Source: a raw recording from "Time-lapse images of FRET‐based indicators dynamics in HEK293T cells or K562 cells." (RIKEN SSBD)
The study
Clustered protocadherins are cell-surface adhesion proteins involved in neuronal self-recognition. Separately transfected human HEK293T populations, one with a FRET donor and one with an acceptor in the protocadherin ectodomain, were mixed and imaged live 24 h later (Olympus FV1000 confocal, 60x).

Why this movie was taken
It is one of a set of one-minute close-ups comparing original with optimized linkers and matched with mismatched protocadherin pairs. Here the donor, mTurquoise2, is in EC1 of a mouse γB2 chimera with EC2-EC3 from γA3; the acceptor, Venus, is in EC5 of γB2. Both have optimized linkers and lack the intracellular domain. Two panels show the same 27.6 x 7.2 µm field: top, cyan, donor (405 nm excitation); bottom, yellow, acceptor excited directly at 515 nm (not a FRET channel). 60 frames, about 1.05 s apart, 0 to 61.7 s. Between frames 10 (9.5 s) and 11 (10.6 s), a full-power 515 nm pulse was aimed at an undrawn 2.8 µm circle, about 78% from the left and 44% from the top of each panel. One plane, lightly smoothed, enlarged 3x; fixed contrast per channel, no drift or fading correction. The brightest acceptor pixels saturate.

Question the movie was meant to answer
Does the donor signal at the targeted part of the contact change after the acceptor pulse, or not, for this pair?

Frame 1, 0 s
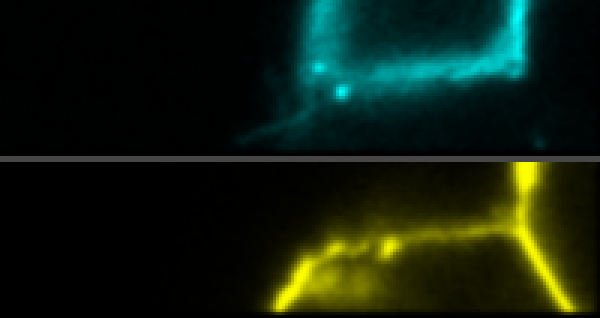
The system is a patch of living HEK293T cells that touch through engineered protocadherins. Full-length clustered protocadherins are known to bind across the gap between cells as antiparallel dimers, with EC1 facing EC4 and EC2 facing EC3 of the partner. A bound pair would therefore bring mTurquoise2 in EC1 close to Venus in EC5, and Venus would quench the donor. Here γA3 EC2-EC3 sits opposite γB2 EC2-EC3, so that part of the interface is mismatched and binding should be weak or absent. Destroying Venus with the pulse tests this: a donor that brightens was engaged in FRET, whereas an unchanged one gives no evidence of it.

Before the pulse, a donor cell sits against acceptor-expressing neighbours, and both proteins mark cell edges more than interiors, as expected for surface delivery. The donor cell's lower side runs along a Venus-positive membrane up to a multicellular corner; the target lies on this stretch, just short of the corner. Venus is weaker here than on the diagonal border below the corner, which is probably two acceptor cells with matched proteins, though two labelled membranes alone could explain that. Donor puncta, perhaps vesicles, and a thin donor process lie at the other end. Overlap shows that the membranes are apposed within optical resolution, not that the proteins are bound.

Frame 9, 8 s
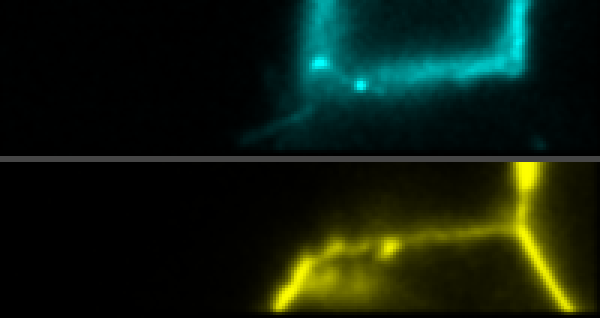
The donor cell is moving mTurquoise2-protocadherin within its lower corner, away from the target, while the contact to be tested keeps its place. Between about 1 and 3 s, one punctum runs about 0.8 µm toward the contact, then wanders within half a micron. That quick, directed step suggests a vesicle carried by a motor along a microtubule and then loosely held, which supports the earlier vesicle reading. At the other punctum, a second patch appears alongside at 5 s; the combined spot is brightest at 6 to 7 s and already shrinking by 8 s. Two carriers may have met or fused, but one confocal plane cannot separate fusion from overlap or a carrier passing through focus. Neither moving punctum has a matching moving Venus spot.

At the targeted contact, Venus keeps its position but loses about a tenth of its signal, faster than the diagonal border below the corner. mTurquoise2 dims by only a few percent. Imaging fade probably explains both, so the acceptor baseline is not flat. This says nothing yet about binding.

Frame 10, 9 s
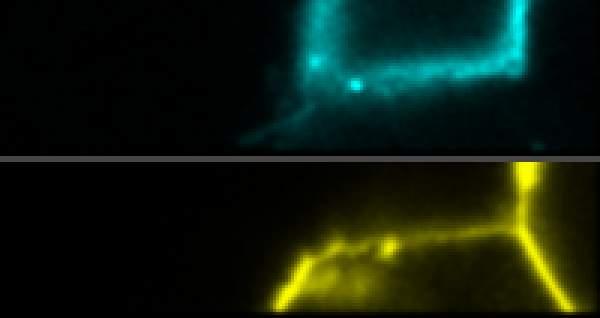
The donor cell's lower corner is still rearranging its mTurquoise2-protocadherin. The punctum that had broadened by 8 s is now smaller and dimmer, so the earlier suggestion of two carriers fusing is weakened. A stable merger should have stayed bright, so two carriers briefly overlapping, or one passing through the focal plane, now fits better. The other punctum stays bright but slips about 0.2 µm away from the target, a much smaller step than its earlier run. That is compatible with a vesicle jostling in place or loosely tethered to the cytoskeleton. The cell borders, the thin process and the Venus spot on the neighbour hold their positions, so the shift is local to the donor cell rather than a stage movement.

At the target, mTurquoise2 and Venus are both essentially unchanged. This is the last view before the pulse, so it sets the level against which any donor brightening must be judged.

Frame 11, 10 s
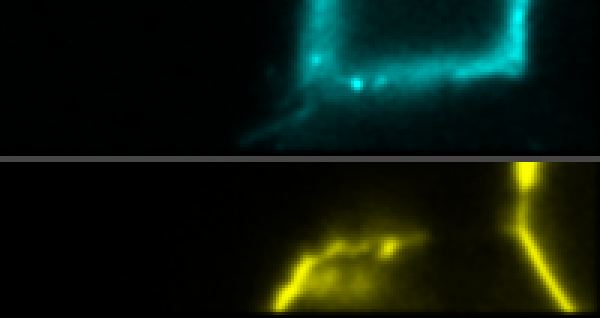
The pulse has destroyed the Venus fluorescence on the acceptor side of the target, removing the possible quencher while leaving the contact in place. The Venus border loses about 95% of its signal over about 3.4 µm, but mTurquoise2 still forms a continuous edge across it, so this is bleaching rather than membrane retraction. Venus also drops by about a quarter on the short border just above the corner, probably from light spilling past the circle. The acceptor cell's interior facing the target dims by about a third, so the beam probably bleached nearby internal protein as well. The gap's edges are still sharp, so little unbleached protein has diffused in so far.

The donor cell shows no mTurquoise2 step. Small gains toward the corner continue beyond the Venus gap, and the farther part of the same edge dips by a similar few percent, as does the unbleached stretch beside it. That pattern is frame-to-frame flicker rather than unquenching, although one frame cannot settle a small effect.

Away from the target, a faint new donor punctum appears beside the bright one, probably another carrier entering focus.

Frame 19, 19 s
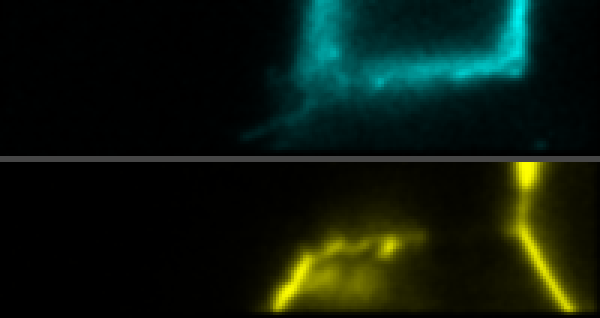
The donor cell still shows no mTurquoise2 step matching the Venus gap about 9 s after the pulse. Relative to the unbleached stretch beside it, the donor edge facing the gap has changed by no more than 2 to 4%, close to its own flicker. This fits little or no FRET, as expected if the mismatched EC2-EC3 prevents binding.

Venus-protocadherin has barely refilled the gap, and its edges remain sharp. A faint line visible from about 15 s amounts to only 6 to 7% of the level before the pulse, little above what the pulse left behind. Lateral diffusion and delivery are therefore slow on this scale, perhaps because proteins are clustered or tethered; without the intracellular domain, direct cytoplasmic anchoring is unlikely. The acceptor therefore stays depleted, keeping the test valid.

Elsewhere, the donor cell's brightest punctum disappears between 12 and 14 s, while a faint patch appears briefly deeper in the cell. A carrier may have moved inward or left focus; fusion with the membrane is not shown. Its dimmer neighbour stays near the edge, while the punctum higher on the side shifts by 18 s and becomes a diffuse patch by 19 s.

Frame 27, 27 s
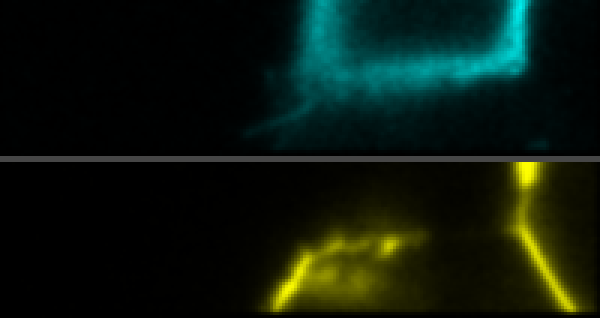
The targeted contact still gives no sign of FRET about 17 s after the pulse. The mTurquoise2 edge facing the bleached stretch stays continuous and fades together with the unbleached stretch beside it, with no lasting brighter segment matching the Venus gap. The mismatched EC2-EC3 is therefore still the likely reason, although weak binding, or binding by only a few molecules, could escape detection.

The acceptor cell has restored no measurable fluorescent protocadherin since 19 s. The faint Venus line across the gap stays at about 6% of its level before the pulse, so it is mostly residual protein that escaped bleaching rather than new arrivals, and the quencher remains largely depleted. Unbleached Venus spots beside the gap keep their places and dim, probably from imaging fade.

In the donor cell, the last bright punctum near the lower edge elongates at 20 s and is gone by 21 to 22 s. A carrier leaving the focal plane or fusing with the membrane could explain this; no spreading signal is seen that would favour fusion.

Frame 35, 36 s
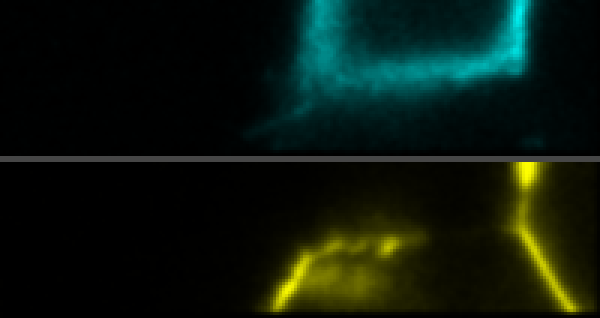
The contact is essentially in a steady state about 26 s after the pulse, and the donor cell still shows no new response to losing the acceptor. With Venus still depleted, any unquenched mTurquoise2 should stay bright. Across the gap, the donor signal follows the unbleached stretch beside it to within about 2% on average, while both fade by about a tenth from their level before the pulse. The donor edge next to the corner is brighter than the stretch farther along, but it was already brighter by more than a tenth before the pulse, and the brightness continues past the gap into the donor cell's side border. The local amount or orientation of membrane explains that better than FRET. Little or no binding remains the likelier reading for this mismatched pair.

The acceptor cell has not visibly refilled the gap beyond its faint residual line. Its unbleached spots beside the gap also hold their places, which favours slow exchange of protocadherin along this membrane. In the donor cell, one faint punctum shows near the lower edge at 29 s, in a single frame, probably a carrier crossing the focal plane.

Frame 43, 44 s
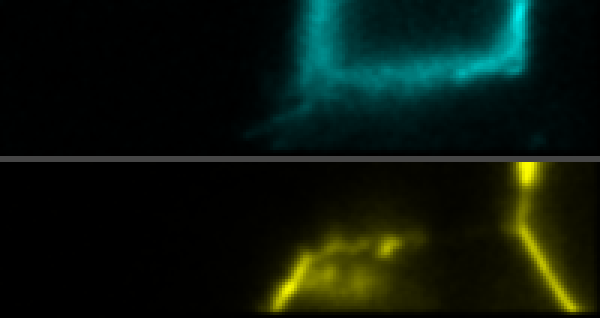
The contact stays in its post-pulse steady state about 34 s after Venus was destroyed, and the donor cell shows no sustained mTurquoise2 rise. A small bright patch on its edge, within the target, is conspicuous at 37, 39 and 44 s but weaker in between. Averaged over its area the patch varies by only about 2%, and it marks the end of the brighter corner-side stretch that was present before the pulse. Unquenched donor should stay bright while its acceptor is missing, so this flicker fits small membrane movements through the focal plane, or local clustering, better than loss of FRET. Little or no binding by the mismatched pair remains the likelier reading, without excluding a small effect.

The acceptor cell has still restored only a trace of Venus across the gap, and the bright spot beside it stays put. Its hazy internal Venus pool stops fading and brightens slightly after 36 s, while the border spots above it lose about a tenth. Internal membranes moving into focus, or a slight tilt of this part of the cell, could explain that; uptake from the surface is possible but not shown. None of the pool visibly reaches the gap. In the donor cell, no discrete punctum can be followed near the lower edge.

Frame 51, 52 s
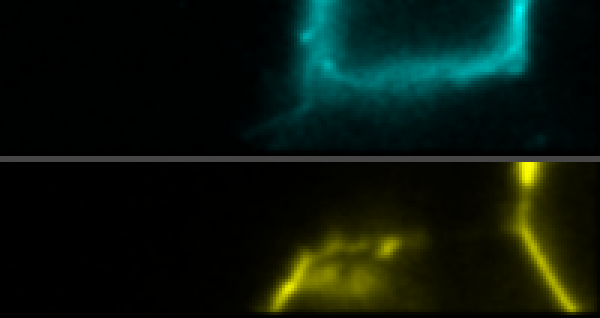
The donor cell is rearranging mTurquoise2-protocadherin at its lower corner away from the target, after a spell with no trackable puncta there. From 45 s a thin curved line rounds this corner, and an elongated spot on it at 47 to 49 s is gone by 51 s. One punctum shifts about half a micron between 48 and 49 s, then holds its place to 52 s, while another appears higher on the side and brightens in place. A step followed by a pause fits a carrier that moves and then docks, whereas the line could be a membrane tubule or a fold of the cell edge entering focus. None has a matching Venus change, so this is probably the donor cell's own traffic.

At the target, the donor patch seen at 44 s is no longer distinct at 52 s, although the edge keeps its older gradient, brighter toward the corner. Venus across the gap remains only a trace. With the acceptor still depleted, loss of the patch supports flicker rather than unquenching, and this mismatched pair still shows no clear FRET.

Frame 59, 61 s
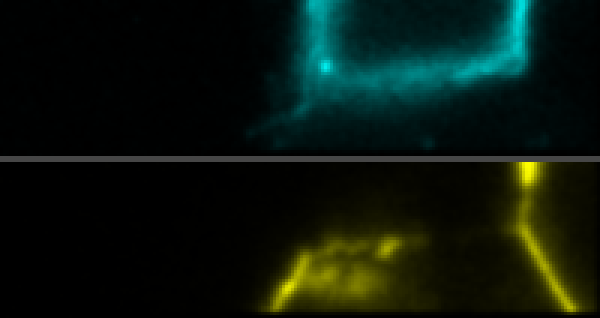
The donor cell is again moving mTurquoise2-protocadherin at its lower corner away from the target, now along its side in opposite directions. The punctum higher on the side drifts little until about 59 s, then runs farther up at about 0.6 µm/s and reaches the limit of the field by 61 s. Meanwhile the weak corner spot gives way to a broad patch at 59 s and a bright, elongated one at 60 s. By 61 s a compact spot lies about 0.6 µm farther down. Two simultaneous, oppositely directed runs fit motor-driven carriers better than changes of focus, although fusion is not shown. The curved line at this corner fades. A faint donor-channel spot also appears below the contact at 60 to 61 s, of unknown origin.

About 51 s after the pulse, Venus is still only a trace across the gap, so exchange into it is slow throughout. The acceptor cell's hazy internal pool brightens slightly while its borders fade, again without reaching the gap. The mTurquoise2 edge near the corner remains brighter than the stretch farther along, as before the pulse, with no lasting step. This mismatched pair gives no convincing unquenching, consistent with little or no binding.

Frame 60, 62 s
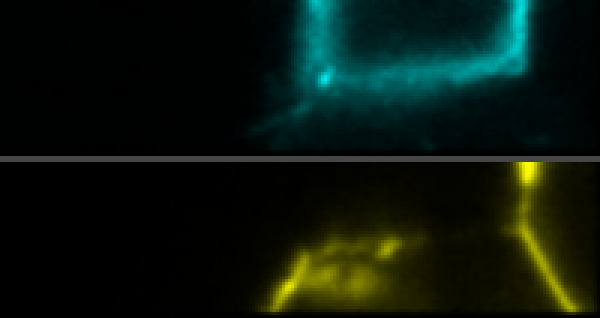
The donor cell is still moving mTurquoise2-protocadherin at its lower corner away from the target. The compact punctum there continues down toward the cell's lower edge, covering about 0.6 µm in one second, the same pace and direction as in the second before, and stretches slightly with a short tail behind it. A repeated step at that speed fits a motor-driven carrier, and makes one carrier simply replacing another in focus less likely. With no matching Venus change, it is probably the donor cell's own traffic. The faint spot below the contact persists but is dimmer, and its origin is still unclear.

At the target, the donor edge grades smoothly toward its brighter corner end, with no boundary matching the Venus gap. It ends about a fifth below its level before the pulse, much like the unbleached contact beside it. The acceptor cell has still restored only a trace of Venus there after about 51 s. The movie therefore ends without convincing donor unquenching. That is consistent with the mismatched EC2-EC3 allowing little or no binding, though it does not exclude a rise of a few percent.

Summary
The donor HEK293T cell carries mTurquoise2 in EC1, and its neighbours carry Venus in EC5. Bound protocadherins should bring the dyes close enough for Venus to quench mTurquoise2, so destroying Venus tests binding. Before the pulse (0 to 9.5 s), both membranes were apposed and the target kept its place, though its Venus faded by about a tenth, while donor puncta moved at the far lower corner. By 10.6 s, about 95% of Venus was lost over about 3.4 µm, while a continuous donor edge showed that the donor membrane stayed in place. The donor edge was brighter toward the multicellular corner both before and after the pulse; small patches there, notably at 37 to 44 s, were flicker. Venus across the gap stayed at 6 to 7% of its earlier level to 61.7 s, with no measurable refilling. The acceptor cell's internal Venus pool brightened slightly after 36 s while its borders faded. The donor cell's puncta disappeared between 12 and 22 s; others appeared from about 47 s, and two ran in opposite directions along the cell's side after 59 s.

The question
The donor does not change convincingly after the pulse. Frames at 9 and 10 s bracket the bleach: Venus disappears, but the mTurquoise2 step is only about 1 ± 1%. Relative to the unbleached contact beside the gap, the donor shifts by about 2 to 3% on average, close to its flicker, while Venus stays depleted. The same measurement finds immediate rises of about 24% and 40% in two matched γB2 movies of this set. It finds about 17% for chimera with chimera, so the chimera donor can report binding. Two other mismatched movies, one with donor and acceptor roles reversed, give only 3 to 4%. The movie therefore answers no for any rise of the matched size; one of a few percent cannot be excluded. The result fits the mismatched EC2-EC3 preventing binding. It does not prove it alone, because sparse binding or unfavourable dye geometry could look alike.

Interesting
1. Venus-protocadherin does not measurably refill the gap in 51 s, although it lacks the intracellular domain. Cis clustering could hold it: γB ectodomains form cis dimers in solution (PMC5106212), and γB4 lacking the intracellular domain forms ordered arrays between HEK293 cells (PMC11830823), although those also need trans binding. A depleted local pool could also contribute, since the pulse dimmed the nearby interior too. The slow refilling is clear, the cause uncertain. FRAP on free and contacting membrane, with cis-interface mutants, would test this.

2. Donor puncta make steps of 0.5 to 0.8 µm, then pause, disappear or reappear, and near the end two run in opposite directions at about 0.6 µm/s. They are probably motor-driven carriers, though focus changes could mimic some events. I am fairly confident of transport, but not of whether cargo is leaving or reaching the surface. Fast volumetric imaging with Rab markers and nocodazole would test it; a pH-sensitive tag would reveal fusion.

3. A bright Venus spot beside the gap keeps its place throughout, although it fades. It could be a stable protocadherin cluster or a membrane fold. Persistence is clear, identity is not. A membrane dye, three-dimensional imaging and bleaching the spot alone would separate these.

